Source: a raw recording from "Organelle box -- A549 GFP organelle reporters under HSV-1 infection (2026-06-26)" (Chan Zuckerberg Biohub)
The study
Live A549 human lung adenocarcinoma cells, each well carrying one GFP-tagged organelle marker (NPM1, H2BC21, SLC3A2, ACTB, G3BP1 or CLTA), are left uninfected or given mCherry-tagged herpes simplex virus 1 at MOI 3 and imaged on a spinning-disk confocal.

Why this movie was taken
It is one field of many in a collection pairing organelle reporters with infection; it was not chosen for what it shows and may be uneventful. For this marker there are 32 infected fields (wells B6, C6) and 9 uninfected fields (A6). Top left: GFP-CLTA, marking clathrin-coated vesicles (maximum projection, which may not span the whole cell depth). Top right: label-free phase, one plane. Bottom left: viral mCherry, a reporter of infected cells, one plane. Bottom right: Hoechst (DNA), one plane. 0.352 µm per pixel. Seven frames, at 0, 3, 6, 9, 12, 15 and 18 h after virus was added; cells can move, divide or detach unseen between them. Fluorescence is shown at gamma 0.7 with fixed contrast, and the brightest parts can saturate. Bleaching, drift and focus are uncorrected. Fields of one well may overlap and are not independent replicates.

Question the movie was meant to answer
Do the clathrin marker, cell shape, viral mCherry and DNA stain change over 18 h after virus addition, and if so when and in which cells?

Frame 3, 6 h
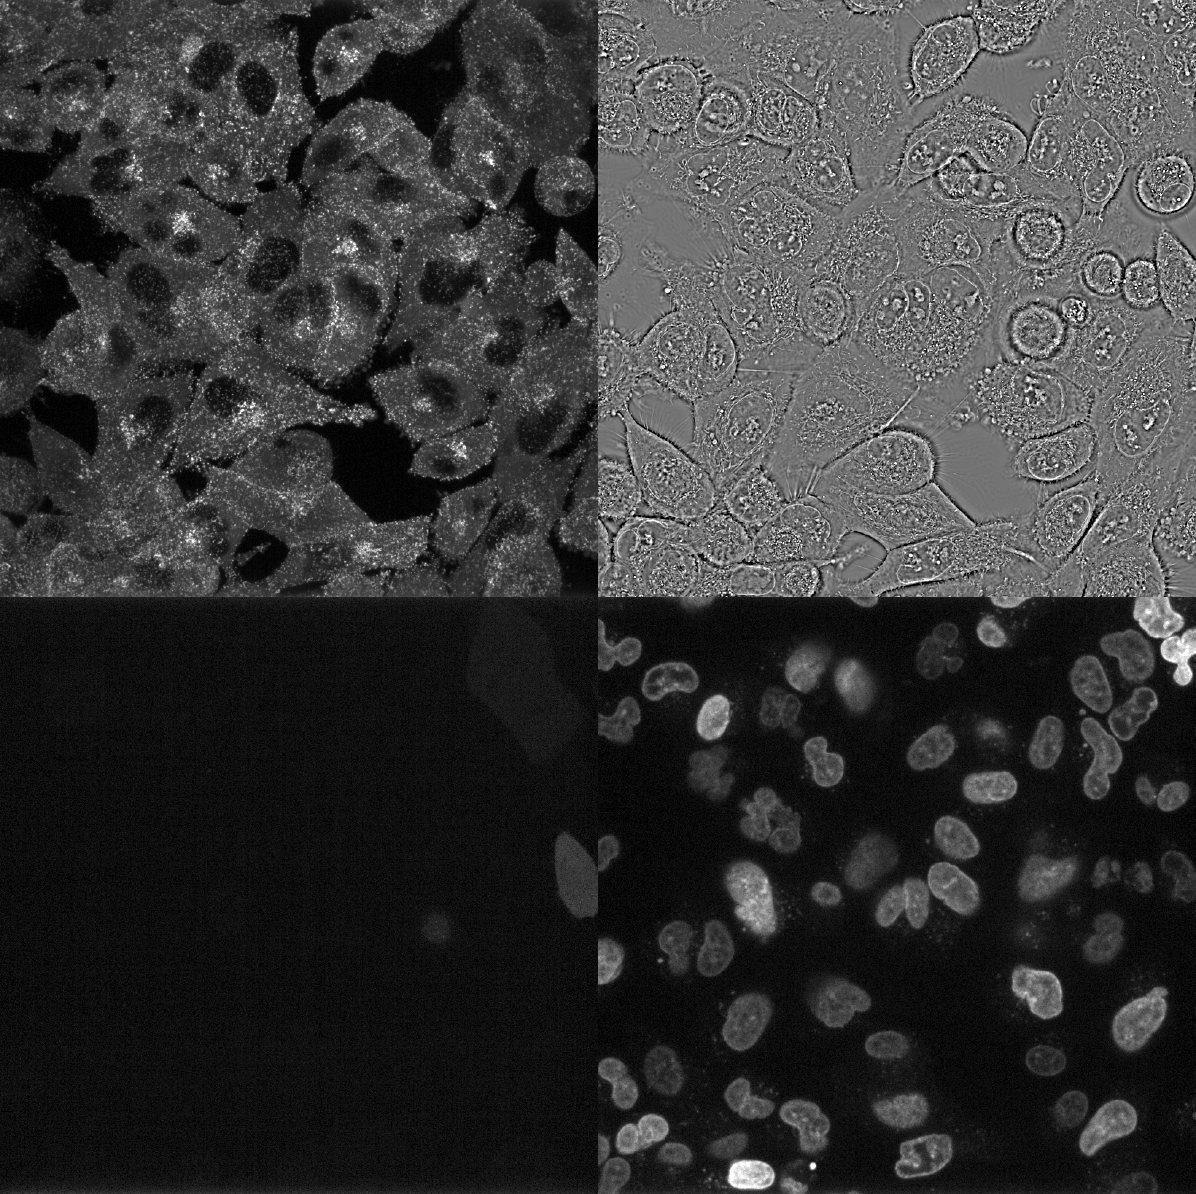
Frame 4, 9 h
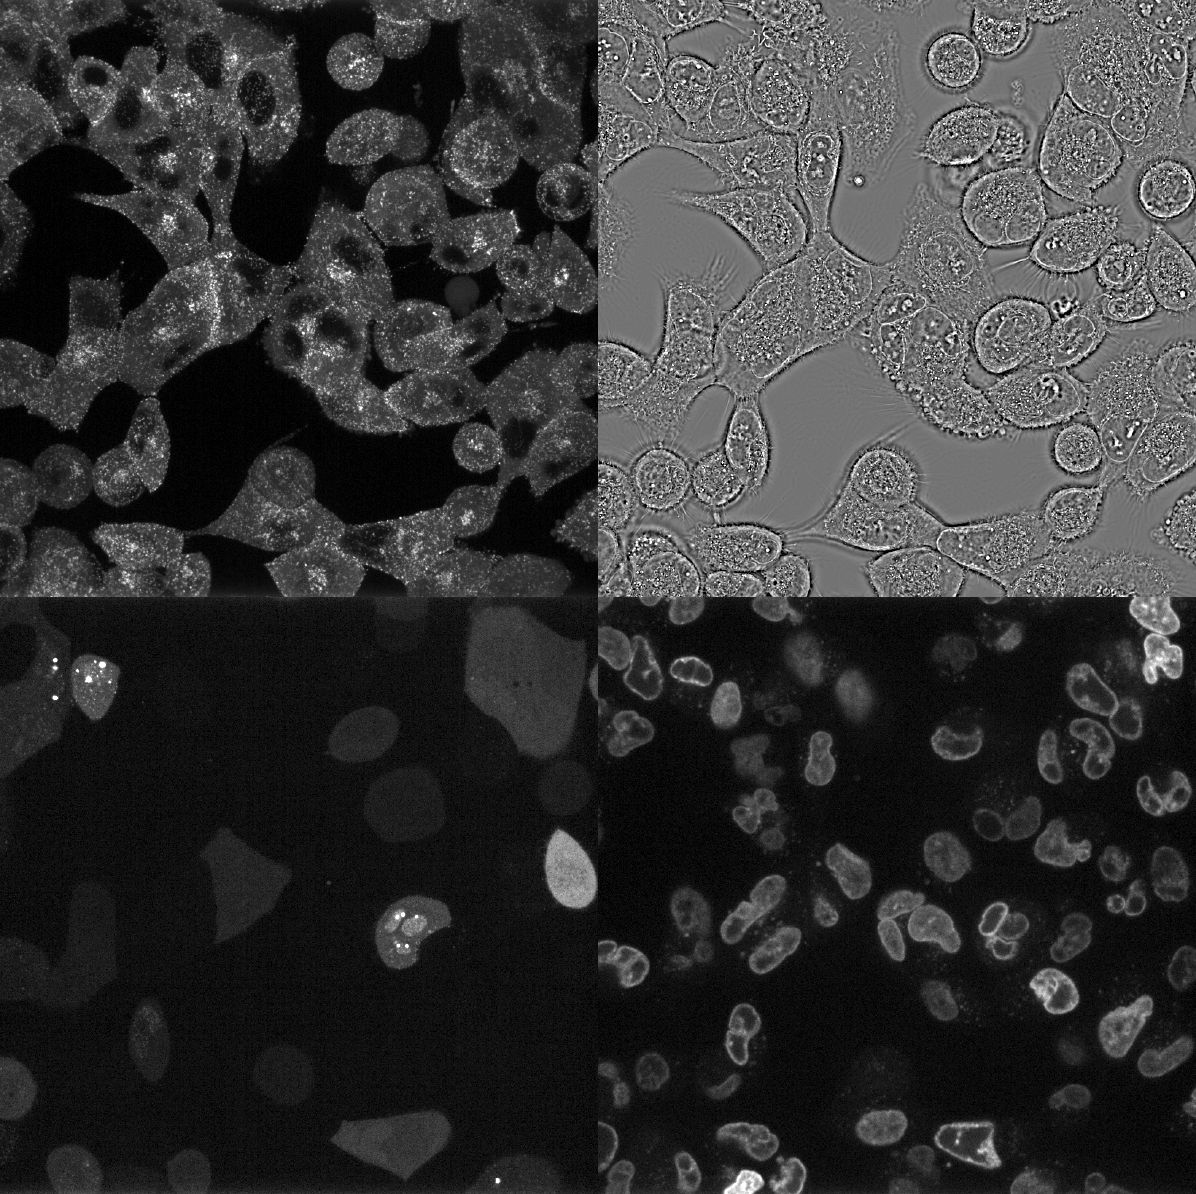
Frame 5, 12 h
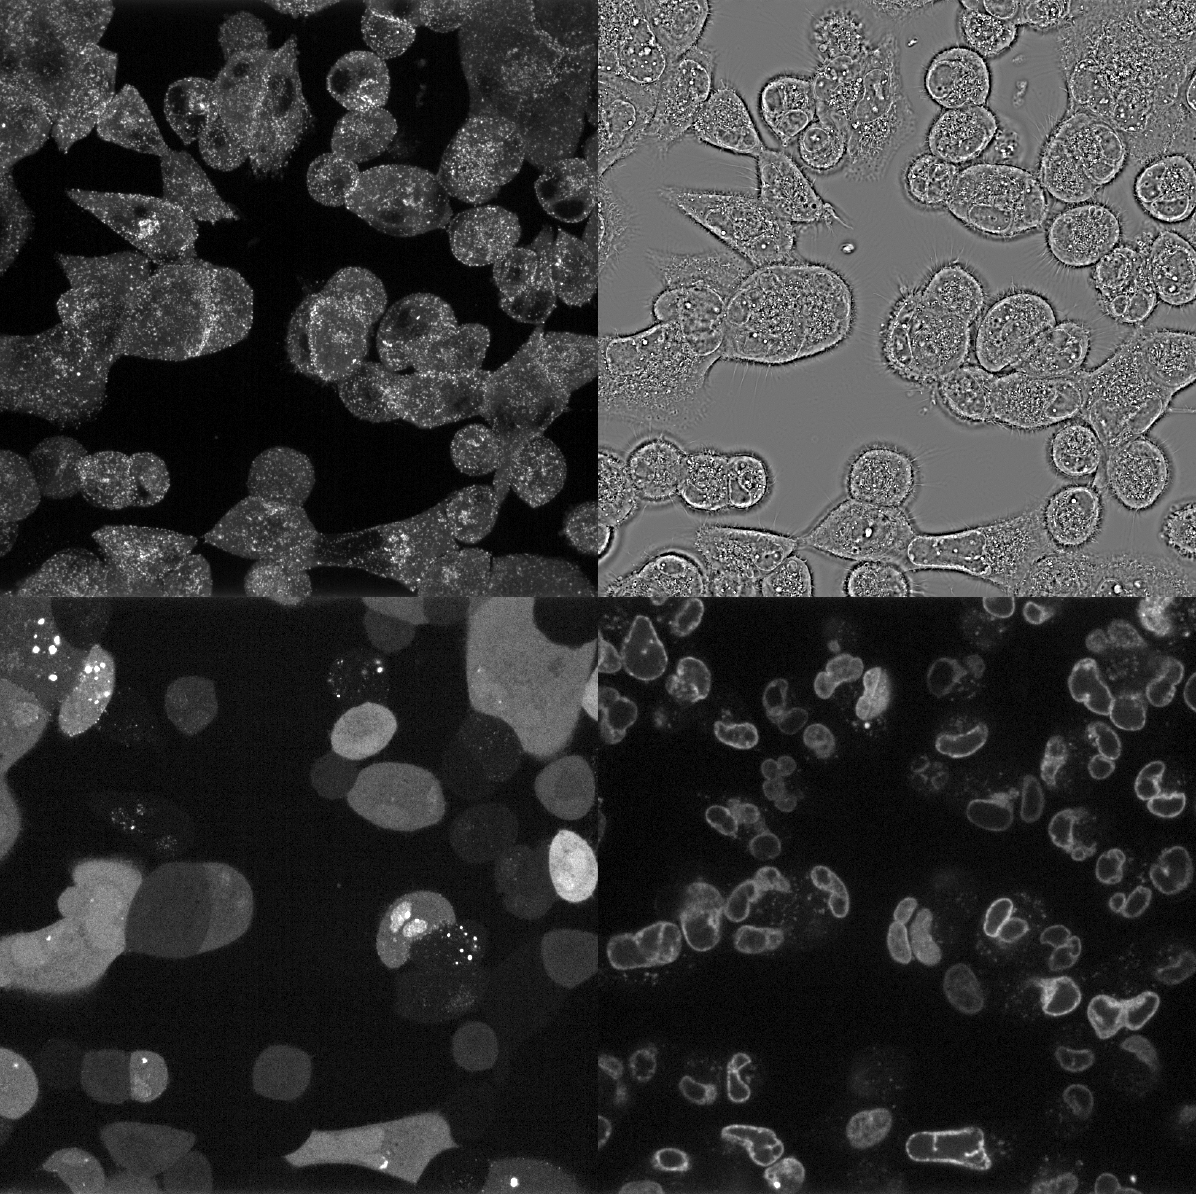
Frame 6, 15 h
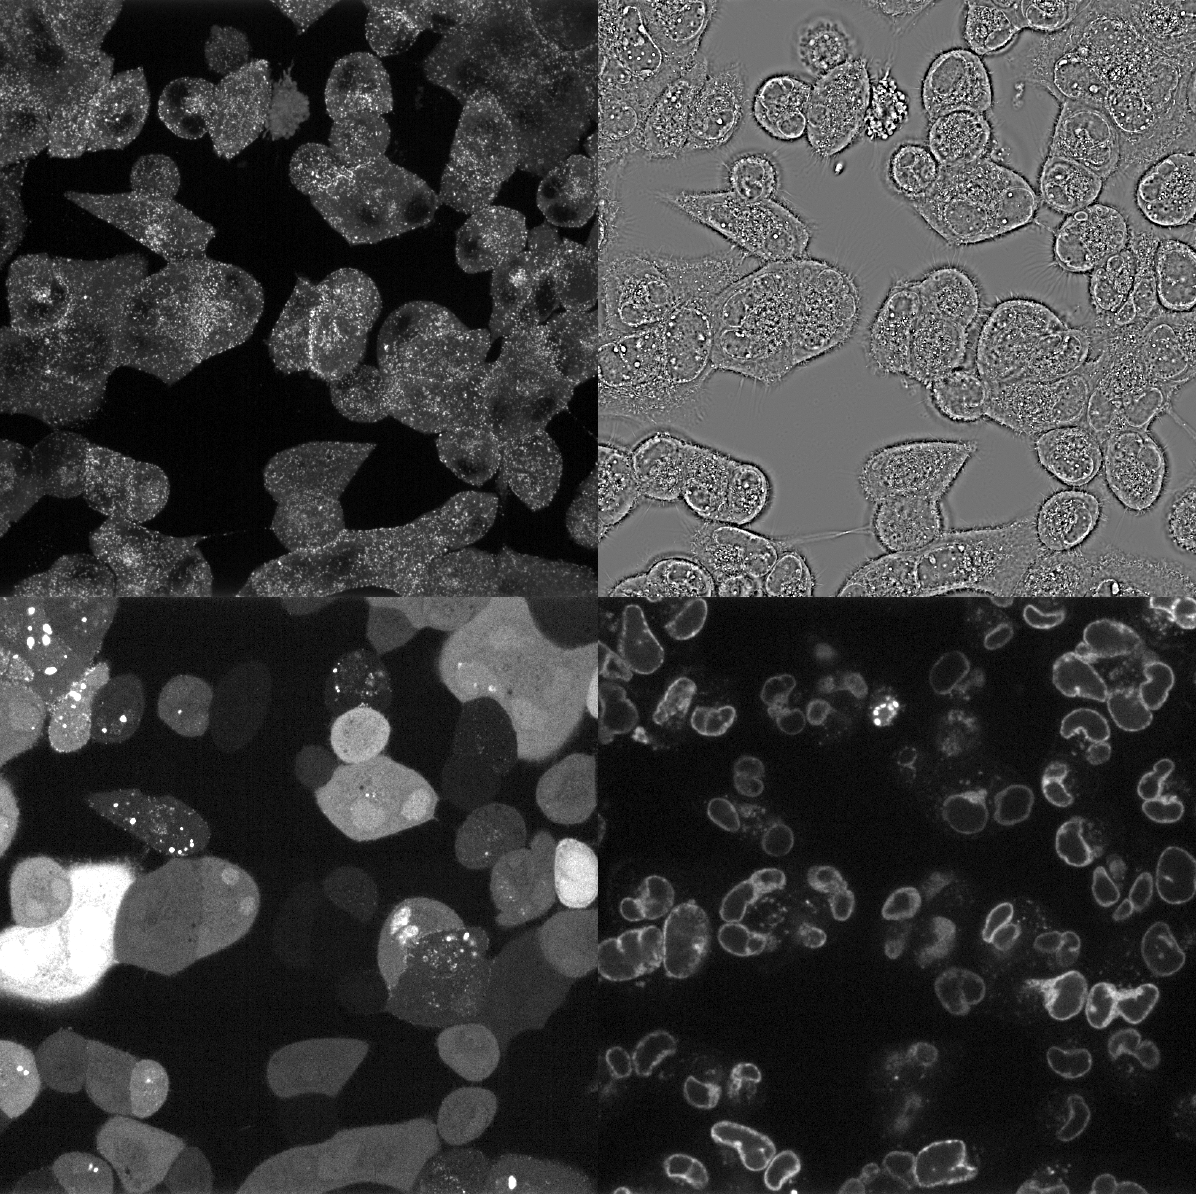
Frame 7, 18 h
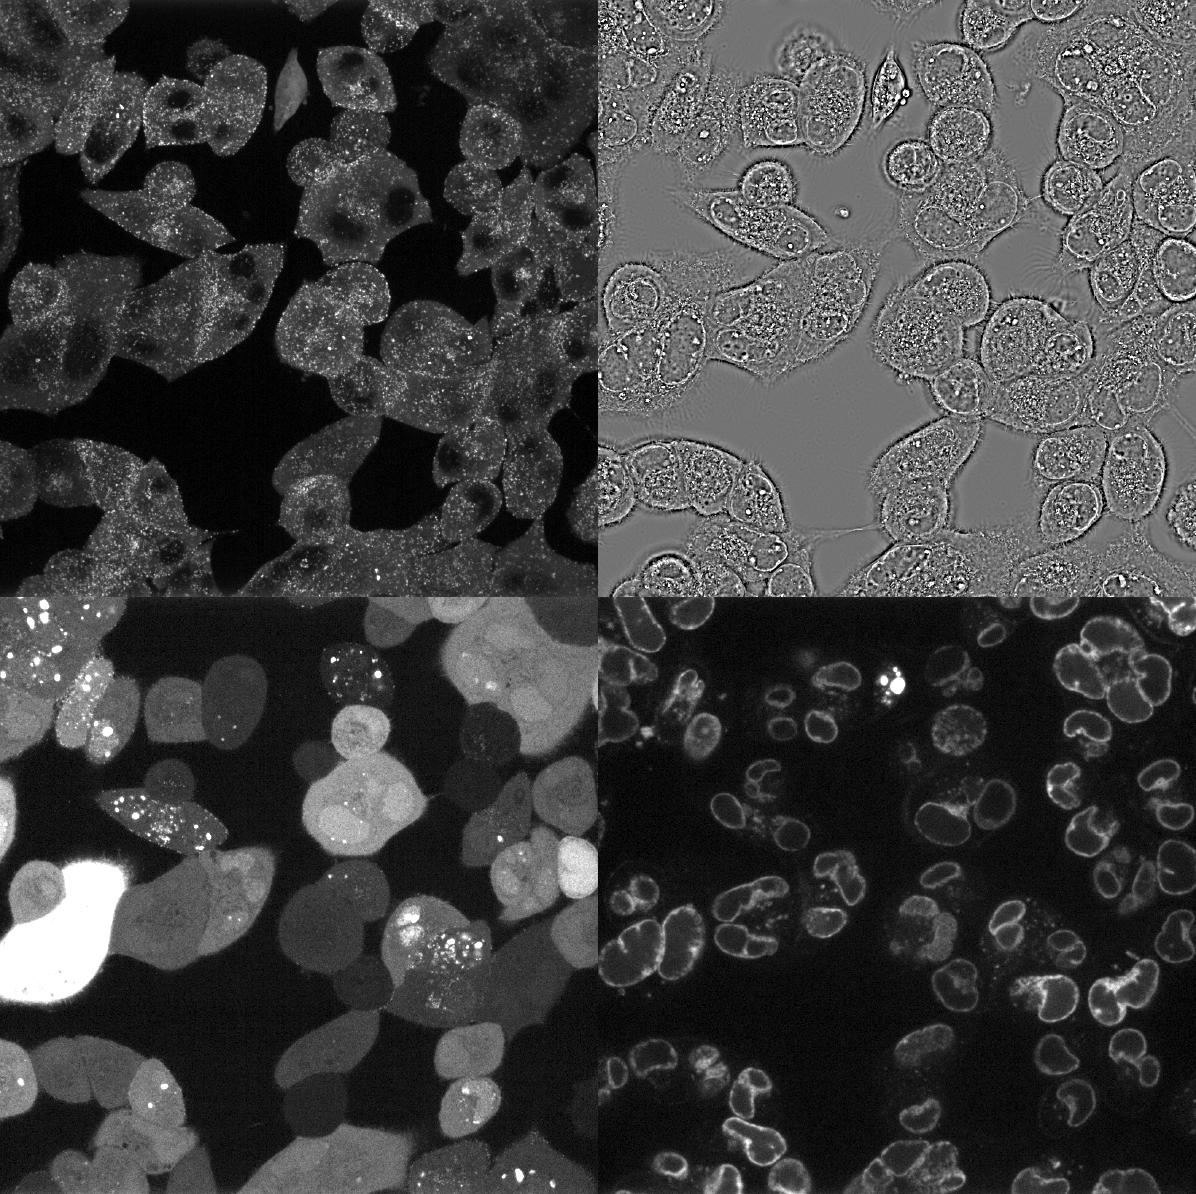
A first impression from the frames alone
Distinct reporter phenotypes coexist in touching cells: diffuse, diffuse plus bodies, and foci nearly alone. Some cells fill evenly with mCherry, others combine haze with bright bodies, and at least three show foci with little diffuse signal at 12 h. The broad cell positive since 6 h never acquires comparable bright bodies, so the classes are not simply stages of one sequence. The background states only mCherry-tagged virus. A mixed stock, recombinants or revertants, or host-dependent aggregation of one fusion protein could explain this (inference).

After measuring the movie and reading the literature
Infected neighbours show smooth or speckled viral reporter
In four infected fields, most cells first showed the herpes virus's red reporter as an even glow while a minority first showed it as bright specks, but cells change pattern over time and the movies cannot say whether one virus or several cause this.

What caused these patterns is untested: the archive gives no construct or genotype, and staging by DNA rim gave no significant difference.

What is seen is this. When the viral red reporter appears, nuclei in neighbouring cells do not look alike. Of 55 nuclei linked from negative to positive in four infected fields, 39 were first seen smooth and 16 with specks; a strict threshold cuts the latter to 5 of 54. The three cells the first reader named are foci-first, for example the spindle cell at 12 h with haze 12 and a focus of 601. None of 410 nuclei in two uninfected fields is positive. All three other infected fields opened repeat it, though one loses its foci-first nuclei at the strictest setting, and they come from two wells only.

Two parts of the claim fail. The broad cell, offered as proof that the classes are not stages, gains bright bodies over one nucleus from 9-12 h. 'Foci nearly alone' does not last: haze in all three cells reaches 75-236 by 18 h. Patterns also switch: 18 of 109 smooth nuclei gained foci by the next frame, and 10 of 59 lost them. Foci are commoner at higher haze, 22/110 rising to 43/114, yet most bright objects show none. So there are two mixed tendencies with intermediates, not clean classes.

At 9 h 79 of 98 foci lie in the Hoechst mask, about twice the area share; later 54-58% do. Phase brightness at foci is inconsistent across fields and is not relied on.

Can the imaging produce it? Gamma and saturation cannot make specks in some cells only, and GFP maximum projection does not touch the red channel. But red is one plane and frames are 3 h apart, so foci can be missed and a brief smooth phase hidden; both blur the boundary between patterns and the foci-first count.

The closest paper opened, PMC3432071, shows tagged VP26 forming nuclear aggregates that depend on tag, cell type and stage. One condensing reporter governed by cell or nuclear state is my best guess (about 50%); mixed genomes come next (about 25%). The record's phrase that mCherry 'fills infected cells' counts against a capsid tag. In two multinucleate cells only some nuclei bore foci at a given time, but unequal timing or depth explains that.

Left as new is only the live coexistence and switching of the two patterns in this setting. A known kind of viral protein aggregation and cell-to-cell variation suffices.

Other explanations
1. Mixed stock or recombinants, one genome making soluble mCherry and another an aggregating form (about 25%, inferred, lowered). For: opposite first patterns at the same hours in touching cells; MOI 3 co-infection could give mixtures and conversions; few HSV genomes start expression per cell in a published study. Against: conversions, intermediates and the haze trend need no second virus; no genotype data.
2. Focal plane, threshold and 3 h sampling exaggerate one broad continuum (about 15%). For: foci-first falls from 16/55 to 5/54 with threshold; 10/59 foci-to-smooth losses; one red plane. Against: foci of 600-860 at haze 12-23 in two cells, and 0/410 uninfected objects.
3. Uptake or lysosomal mCherry as the main cause (about 7%). For: many later foci are cytoplasmic. Against: 79/98 are in the nuclear mask at 9 h.
4. Bleed-through or debris (under 3%). Against: 0/410 uninfected objects. Noted: GFP is slightly higher at foci than nearby in 7 of 15 movie-frames at p<0.05, small and without matching specks in control red.
5. A strict diffuse-then-foci sequence: not favoured, because 5-16 nuclei were first seen with foci, but a short smooth phase within 3 h is not excluded.

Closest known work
Nearest: PMC3432071 (opened). Fluorescent VP26 HSV-1 makes nuclear aggregates that depend on tag, cell type and stage; nuclei scored none, single, grainy or aggregate over time. Same: nuclear bodies in a rising fraction of infected cells. Differs: known VP26 fusions, fixed cells for that time course, no whole-cell smooth class in those four categories. What is left as new: only the live coexistence and switching of smooth and speckled reporter in A549 with an unspecified mCherry virus.
PMC4664988 (passages opened): assemblons as dead-end capsid-protein aggregates; compensatory mutations altering FP-VP26 expression; recombination between fluorescent proteins as a hazard; mCherry-VP26 pseudorabies virus tested. Differs: no such mixed pattern in the passages read.
PMC5138200 (passages opened): limited number of HSV genomes expressed per cell, three-colour mixtures; bears on rival 1.
PMC7948757 (passages opened): cells at different stages at one time, with ICP0, gC, gM and VP26 tags.
PMC6570482 (opened, no match for reporter terms). PMC10374626, PMC5676043, PMC12716837, PMC5977239: search openings only.

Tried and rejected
Red-channel cell outlines oversegmented, so Hoechst objects were used; they split or merge lobed nuclei and recover fewer in uninfected fields. The base focus threshold 35 + 0.35 x haze sits above all 879 control objects (99th percentile 15.9, maximum 32.3). Four thresholds were compared, and the foci-first count depends on them. Nuclear linking covers only close, similar-sized pairs, so it favours still cells. Hoechst rim staging was not significant at 9-18 h. Phase brightness at foci: higher than random nuclear points when pooled (149-160 vs 138-139), but against immediate neighbours only 6 of 15 movie-frames reach p<0.05, none in other4 (uncorrected); I therefore drop it as evidence of density. Hand circles missed the broad cell's foci, and the other3 spindle track drifted off its cell and is unused. Untestable here: genotype, other planes, sub-3 h timing, other marker lines.

